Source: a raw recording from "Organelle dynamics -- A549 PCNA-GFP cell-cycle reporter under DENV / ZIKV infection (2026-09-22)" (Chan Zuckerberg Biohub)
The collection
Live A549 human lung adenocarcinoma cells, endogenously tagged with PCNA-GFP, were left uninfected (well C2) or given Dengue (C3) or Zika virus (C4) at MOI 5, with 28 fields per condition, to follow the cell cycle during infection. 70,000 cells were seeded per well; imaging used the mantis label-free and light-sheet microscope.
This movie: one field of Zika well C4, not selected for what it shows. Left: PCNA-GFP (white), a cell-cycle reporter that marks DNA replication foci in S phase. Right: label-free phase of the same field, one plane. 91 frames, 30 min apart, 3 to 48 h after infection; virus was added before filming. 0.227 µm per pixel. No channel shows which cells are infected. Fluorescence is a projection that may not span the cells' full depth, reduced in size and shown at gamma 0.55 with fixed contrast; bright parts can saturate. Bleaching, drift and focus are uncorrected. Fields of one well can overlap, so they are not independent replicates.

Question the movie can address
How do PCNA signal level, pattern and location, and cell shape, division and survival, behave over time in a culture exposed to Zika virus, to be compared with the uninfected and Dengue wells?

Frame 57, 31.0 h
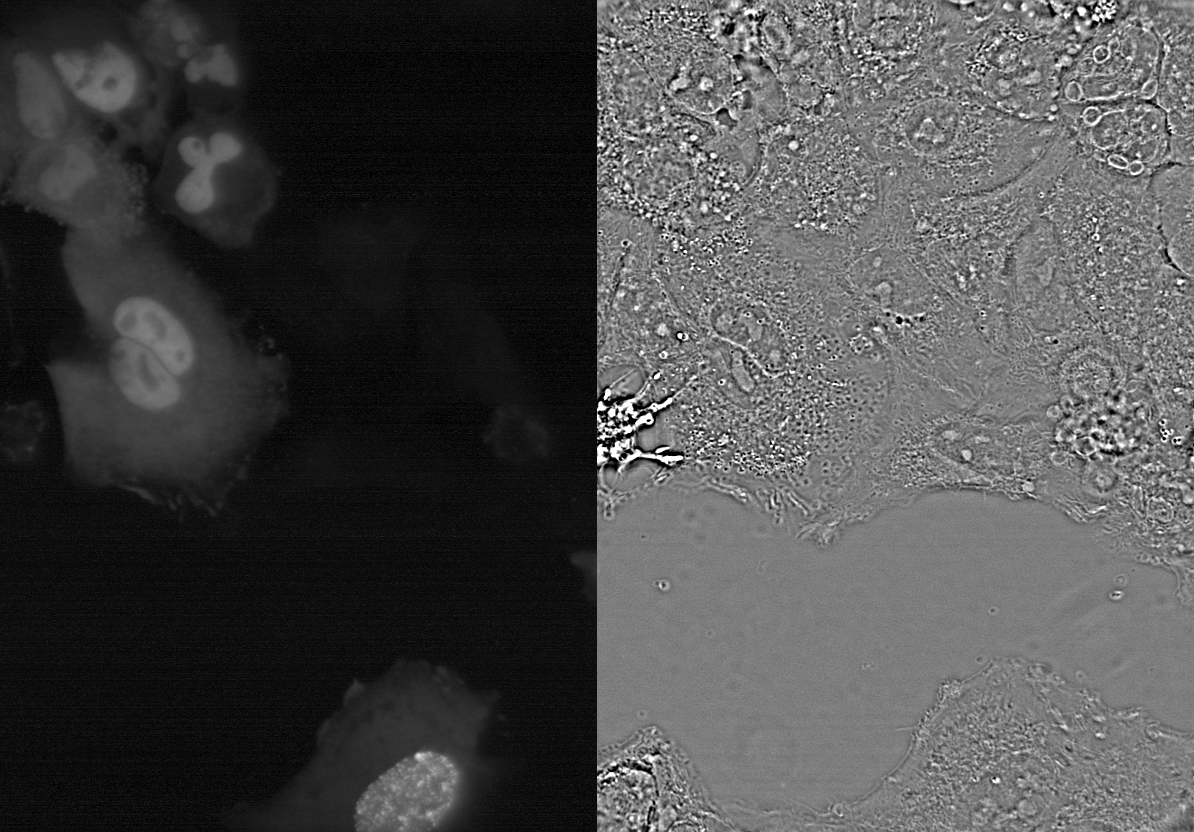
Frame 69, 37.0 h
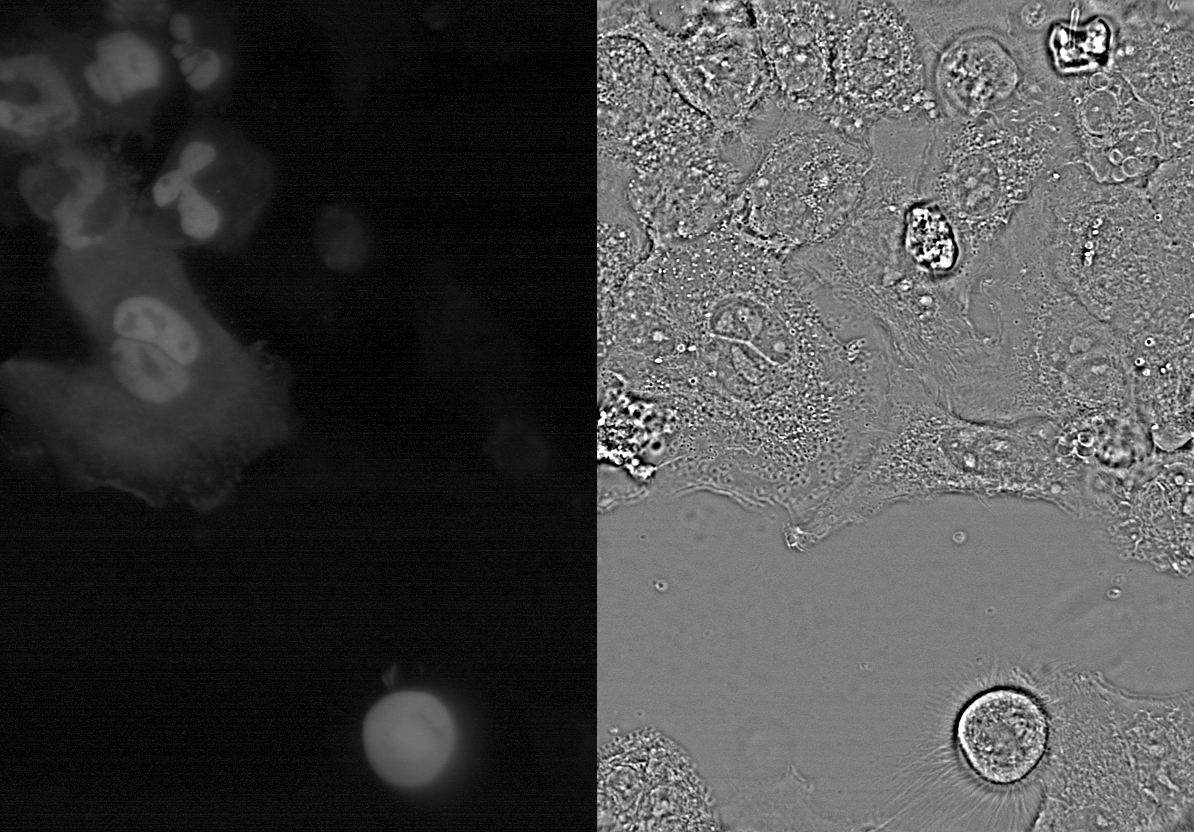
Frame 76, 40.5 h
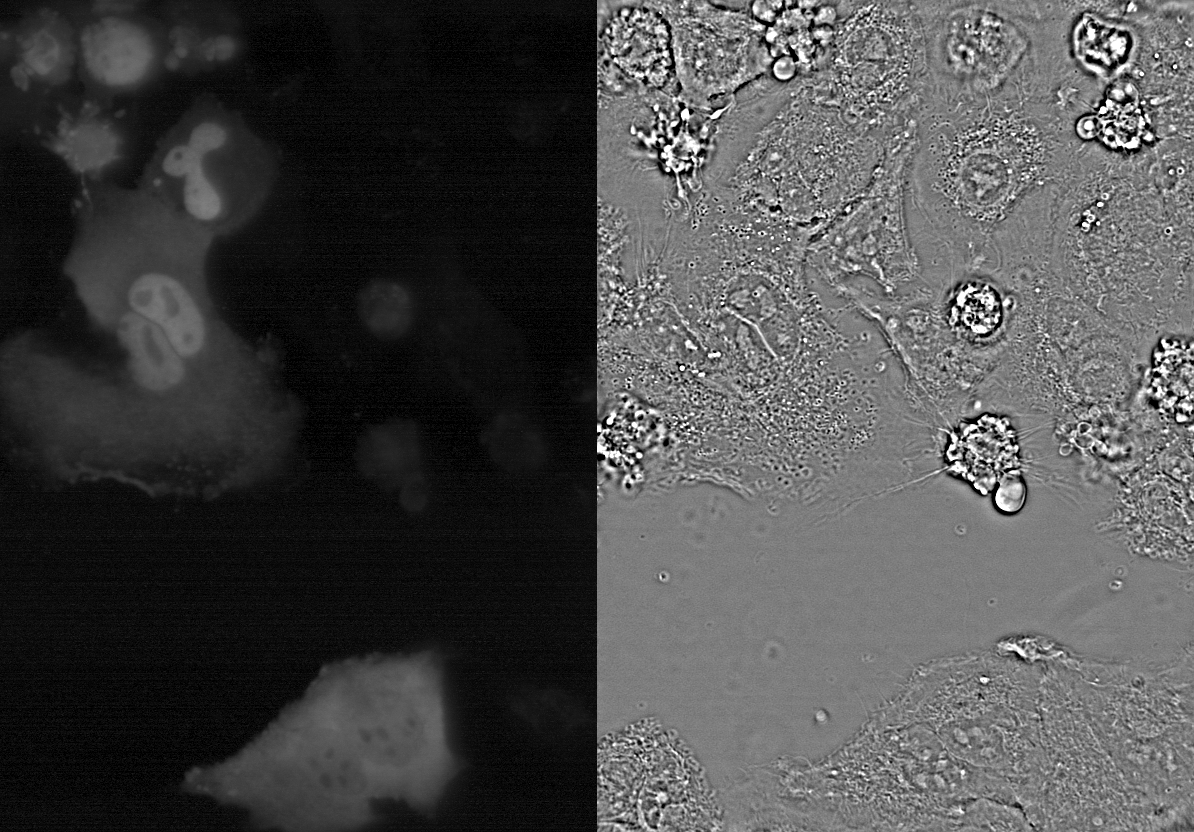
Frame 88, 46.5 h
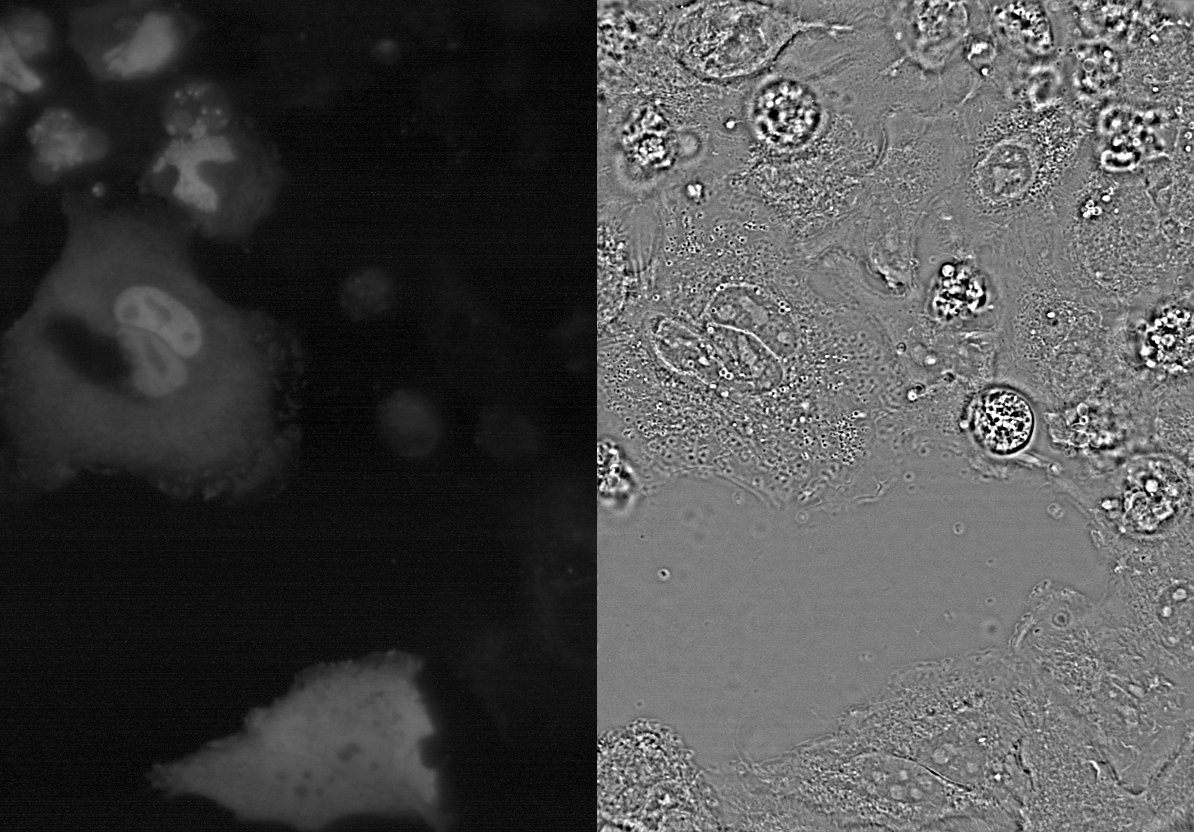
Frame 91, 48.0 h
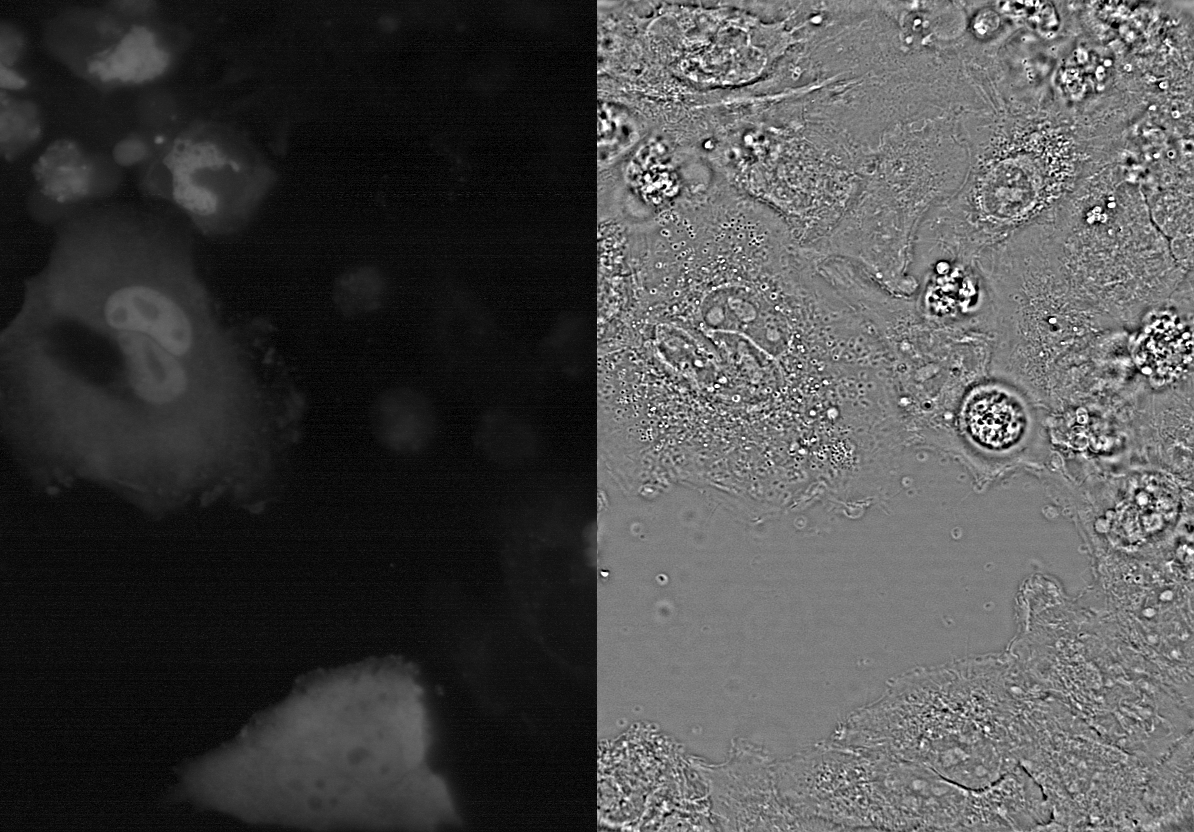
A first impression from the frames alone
Nuclei re-form after mitosis but PCNA stays at cytoplasmic level for over 10 h. Seen: PCNA is excluded from two pale nuclei at 37.5 h, then equals the cytoplasm, with dark nucleolus-like spots, through 48 h. The mother held clearly nuclear PCNA at 35-36 h, so the change follows mitosis. Known: a re-sealed envelope normally re-imports PCNA, and uninfected daughters in this collection do so within about 4 h. Inference: import has failed, the envelope leaks, or nuclear retention is lost. Zika effects on nucleoporins are one candidate. Mitosis may expose the defect because it forces the nucleus to be rebuilt. Infection is unmarked and the cell touches the field edge.

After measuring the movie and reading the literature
One divided cell never re-concentrates nuclear PCNA
In one Zika-exposed culture, one of six divisions followed closely gave two daughters whose nuclei did not re-concentrate the DNA-replication protein PCNA in the remaining 10.5 hours of film, whereas daughters of five uninfected divisions did so within about half an hour to five hours; the cause was not tested.

What could not be tested comes first. Nothing here marks infected cells, import, leakage or the envelope, so the cause is open, and the available test for a general Zika effect went against it: only 1 of 6 Zika-well divisions followed frame by frame shows the full phenotype. The other 5 regained nuclear PCNA, one weakly.

PCNA normally sits in the nucleus, spills through the cell when the envelope breaks down in mitosis, and is taken back by the daughters. One bright cell below the gap passes late S phase and G2 with nuclear PCNA (ratio to cytoplasm 2.5-3.4), divides at about 36.5-37 h and gives two flat daughters. Their nuclei are first darker than cytoplasm (0.73-0.80), then near 1 until filming ends 10.5 h after they appear. Phase shows nuclei with nucleoli in both. The observation is confirmed, in one clone of two non-independent sisters.

Bleaching, saturation and focus do not explain it: a non-dividing neighbour in the same frames keeps a ratio near 3 and the clone's total signal is not lost. That neighbour and the mother were measured with wider rings, which inflates the difference, but the daughters' radial profiles remain flat. The projection pulls ratios toward 1 and could hide a modest nuclear excess; it is unlikely to hide the 2-4 seen in other cells.

Daughters of 5 uninfected divisions regained nuclear PCNA, mostly within an hour, including one division at about 43.5 h; the slowest took 4-5 h and reached 2.7. That slow cell overlaps the target for its first 4 h by a stricter ring, and none was followed beyond about 9 h. One of 2 Dengue divisions stayed weak, 0.90-1.22. A uniform uninfected cell is probably anucleate.

Exclusion, then filling to equality without overshoot, suggests nuclei that cannot concentrate PCNA. That is inference. ZIKV is reported to reduce TPR, Nup153 and Nup98 by 24 h (PMC7354628), a plausible route; but an import block after mitosis gives small nuclei (PMC13561880), and these look ordinary by eye. A chance sick clone or lost nuclear retention remains possible. Low G1 PCNA (PMC5464964) does not explain high cytoplasmic PCNA.

The record reports none of this, and searches found flavivirus pore damage but not this failure after mitosis. Decisive: score all 84 fields by time since mitosis with z-stacks, import and leak reporters, and viral staining.

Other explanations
(a) Extreme of normal variation or a sick clone unrelated to virus (about 30%). For: 1 of 6 Zika divisions; a C2 daughter was near-equal for about 4 h. Against: that cell then reached 2.7; 0 of 5 uninfected divisions stayed flat, but none was followed beyond about 9 h.
(b) Loss of nuclear retention, or low-G1/quiescent PCNA, without an import defect (about 15%). For: nuclear PCNA is low for 8-10 h after mitosis and falls on cell-cycle exit (PMC5464964). Against: whole-cell PCNA stayed high here and C2 G1 nuclei exceed cytoplasm.
(c) Projection masking as the whole cause (about 10%). Cytoplasm above or below the nucleus pulls ratios toward 1, and the projection depth is unknown, so a true modest enrichment could be hidden. Against: mother and neighbour read about 3 in the same projection and the daughters are flat with visible nucleoli.
(d) Anucleate daughters: excluded by phase. A uniform C2 cell lasting about 18 h showed no visible nucleus or nucleolus and is probably a cytoplast; if it did hold a nucleus it would be an uninfected counterexample.
(e) Bleaching, saturation, focus, display scaling: not main causes.

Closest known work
Nearest: PMC7354628 (opened, passages): ZIKV reduces TPR, Nup153 and Nup98 by 24 hpi; DENV reduces Nup153, Nup98 and Nup62; envelope integrity is altered and NS2B3 implicated. Same: viruses and time scale. Differs: fixed/bulk assays; the passages read do not treat daughters after mitosis or PCNA. What is left as new is one live clone in which nuclear PCNA fails to return after division; its link to virus is untested.
PMC13561880 (opened, passages): degrading Nup62 in mitosis stalls pore assembly, with impaired import and smaller daughter nuclei. Same: a defect exposed by mitosis. Differs: engineered, no virus; ZIKV spares Nup62 per PMC7354628; nuclei here look ordinary in size.
PMC5464964 (opened, passages): endogenous PCNA reporter; redistributes at envelope breakdown, low for 8-10 h after mitosis, lost in quiescence. Differs: low nuclear level, not equal nucleus and cytoplasm at high total PCNA.
PMC9168989 (not opened, abstract): SARS-CoV-2 M binds PCNA, which is reallocated. Differs: coronavirus, not linked to mitosis in the abstract.
PMC5294983 (not opened, abstract): review of the nucleus in flavivirus replication; background.

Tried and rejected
Automatic whole-cell segmentation was not attempted (crowded, lobed nuclei); discs were hand-placed. The 75th-percentile ring is affected by bright neighbours and edges and was not used for conclusions, but its adverse values are reported. The uniform C2 cell was set aside as probably anucleate. That all late Zika divisions fail was rejected. The first reader's "within about 4 h" for uninfected daughters becomes up to 4-5 h in the slowest, usually within an hour. Not run, as no calls remained: the unopened Zika and uninfected movies, nuclear size, and a common ring radius for mother, neighbour and daughters.

